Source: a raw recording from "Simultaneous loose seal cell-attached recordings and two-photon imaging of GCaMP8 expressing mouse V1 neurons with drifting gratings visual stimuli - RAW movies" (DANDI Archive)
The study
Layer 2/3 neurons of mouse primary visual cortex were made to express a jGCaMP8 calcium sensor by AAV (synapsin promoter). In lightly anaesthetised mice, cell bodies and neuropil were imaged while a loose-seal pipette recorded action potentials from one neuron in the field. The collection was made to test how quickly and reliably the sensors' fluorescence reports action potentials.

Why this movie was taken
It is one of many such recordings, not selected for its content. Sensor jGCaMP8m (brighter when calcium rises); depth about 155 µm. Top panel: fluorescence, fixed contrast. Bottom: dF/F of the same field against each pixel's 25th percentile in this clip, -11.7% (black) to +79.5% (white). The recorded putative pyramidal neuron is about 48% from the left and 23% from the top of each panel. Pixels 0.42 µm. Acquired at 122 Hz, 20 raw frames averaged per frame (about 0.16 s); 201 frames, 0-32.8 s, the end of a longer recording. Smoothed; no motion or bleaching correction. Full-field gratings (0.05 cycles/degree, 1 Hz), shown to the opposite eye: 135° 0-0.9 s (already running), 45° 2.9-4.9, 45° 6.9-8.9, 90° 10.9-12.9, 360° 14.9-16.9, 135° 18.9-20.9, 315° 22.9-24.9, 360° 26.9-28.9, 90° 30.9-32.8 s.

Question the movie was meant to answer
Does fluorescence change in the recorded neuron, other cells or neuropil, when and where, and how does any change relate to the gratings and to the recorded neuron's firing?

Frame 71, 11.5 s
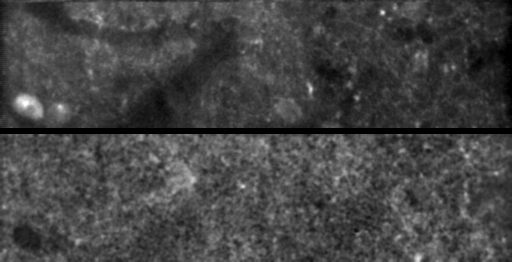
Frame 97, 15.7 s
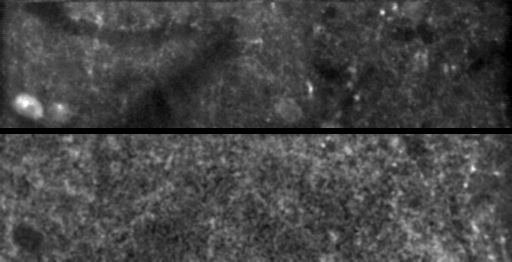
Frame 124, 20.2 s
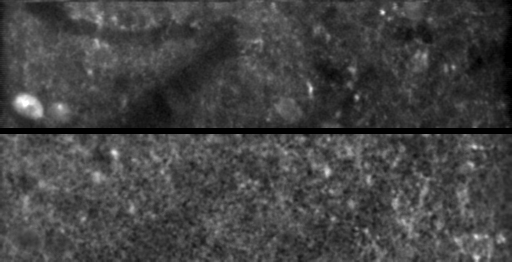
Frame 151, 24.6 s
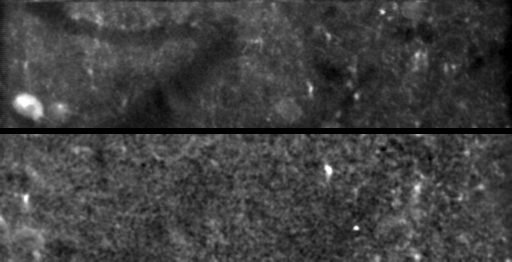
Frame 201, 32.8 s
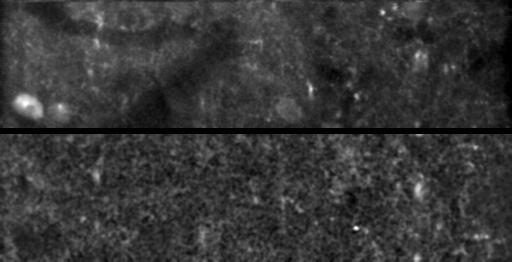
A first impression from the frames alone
A distant soma and process pair are active together, repeatedly, late in the blanks. Seen: the same soma position and the same far-right pair are bright together at 18.7 s and again at 22.5 s, while the neuropil is low. A spot at the position of one member of the pair is also up at 10.2 and 26.2 s. The notes record a soma left of the vessel at 10.5 and 26.4-26.7 s, although the contact sheets cannot prove it is the same cell. All four episodes begin about 1.3-1.6 s after a grating ends and just before the next. They are absent at the sampled times in the other blanks. The notes call this spontaneous. Inference: the repeated pairing and timing suggest a delayed offset or rebound response, a slow network rhythm entrained by the 4 s stimulus cycle, or a recurring ensemble. The pair may even be processes of an axon or dendrite driven by the same input. Four episodes in one clip could still be chance.

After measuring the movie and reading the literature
One cell fired late in four grey blanks
In this one clip from a lightly anaesthetised mouse, one visual-cortex cell body brightened late in 4 of 8 grey blanks between gratings; a pair of bright processes 144 µm away joined it in only 2 of those 4, about what chance would give, and none of five other movies had more such late-blank sites than chance.

The tests that would decide the timing, varied blank lengths and the earlier part of this recording, cannot be run here, and the test of the pairing came out against it.

The first reader saw a soma and a distant pair of processes bright together late in two blanks and suspected four episodes. The soma part holds: one cell rises late in 4 of 8 blanks, at 10.5, 18.5, 22.3 and 26.4 s. Its footprint shows the same cell each time, and the four episodes are the only ones above 4 SD in the plain fluorescence. Neither the dF/F display nor image shifts, at most 0.35 px, could have produced them. Averaging 20 raw frames limits timing to 0.16 s, and the excerpt is only eight blanks. Onsets are 1.40-1.62 s after offset, but 0.9-1.5 s with a 3 SD threshold.

The pair joins in 2 of 4 episodes. The left process has no other event; the right has three more with the soma at baseline, two during gratings, and one during a weak soma bump. If both simply favour blanks, this overlap has a chance of 0.21. The raw correlation of 0.56 beats time shifts, but does not allow for that shared timing. A fixed ensemble or a single neuron is not supported.

Other activity suggests why they sometimes meet. Activity at 45 sites, and at 26 well-separated ones, clusters within blanks more than grating phase explains, though the largest burst among separated sites is not exceptional. The patched neuron fired in the first soma episode and had its largest bursts when the soma was silent. I infer brief local bursts with changing membership; that they are up states is untested.

Is late-blank timing special? Three of 45 sites are confined to that window (P = 0.005 for it, 0.037 for any window), but pooled events show no excess, and the other movies give 0, 0, 0, 0 and 1 such sites, none above chance. The search does find onset-locked sites elsewhere, so it is not blind. Rebound, a rhythm near 4 s and anticipation cannot be told apart with a fixed cycle.

The passages read in the source paper contain no blank-period analysis. The nearest opened paper reports raised spontaneous correlations in isoflurane-anaesthetised V1 (PMC4338011). What is left as new is the timing of one soma and two small sites in one clip: real for the soma, at chance for the pair, and most likely ordinary spontaneous activity.

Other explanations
1. Delayed rebound or offset response in a few cells (about 15%). For: 4 soma episodes 1.40-1.62 s after offset; one spot in five successive blanks. Against: soma silent in 4 of 8 blanks; 45° and 360° each preceded one active and one silent blank; 0 of 5 movies repeat it.
2. Rhythm entrained by, or close to, the 4 s cycle, or anticipation (about 12%). For: intervals 8.0, 3.8, 4.1 s. Against: stops after 26.7 s while the cycle continues. Not separable from rival 1: the deciding test, varied blank lengths, does not exist here.
3. Stable ensemble, or soma and pair as one neuron (<5%). Against: left member absent in 2 of 4 soma episodes; right member active 3 times with the soma at baseline; overlap chance 0.21.
4. Visibility bias (contributes): single spikes of the patched cell in gratings were not detected, so 1-2 soma spikes in gratings would be missed; a 15-25% rise would not.
5. Motion, focus or display artefact (<3%): shifts <=0.35 px; same episodes in the fluorescence panel.

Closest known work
Nearest: PMC4338011 (passages opened). L2/3 mouse V1 calcium imaging under isoflurane; spontaneous correlations rise under anaesthesia and visual stimulation reduces them. Same: anaesthetised V1, co-activity when no grating is shown. Differs: long grey screen before stimulation; no timing within short blanks. What is left as new: only the late-blank timing of one soma and two small sites in one clip.
PMC4537103 (passages opened): flashes evoke a late response starting hundreds of ms later and lasting about 2 s. Differs: awake, brief flashes, virtually all cells, orientation selective.
PMC9722264 (passages opened): slow waves in isoflurane-anaesthetised mice with about 2 s refractoriness. Differs: deeper anaesthesia, mesoscale.
PMC5747522 (passages opened): pigeon thalamic cells keep the rhythm of repeated light cycles. Differs: species, area; tested after stimulation ends.
PMC8376248 (opening only): stable V1 ensembles in awake mice.

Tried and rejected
Not runnable: varied blanks, earlier raw frames, 122 Hz lags, field potential. Came out against the pairing: overlap by blanks P = 0.21, site-filter r 0.36 (rank 13 of 417) and 0.10 (rank 86). Soma versus the (389,18) spot: the soma's 4 blanks all lie inside the spot's 5, P = 0.07, not significant. Came out against a general late-blank surge: 46 vs 42, P = 0.87, and no significant excess in five movies. Different somata: rejected by footprint. Motion: rejected. Positive control: the same search finds grating-onset-locked sites in rec_15986824. Corrected from my first draft: the right member's 18.03 s event is not clearly solo (soma 3.4 SD), so solo events are 3, not 4; and the first burst test did not control for grating drive, now done.

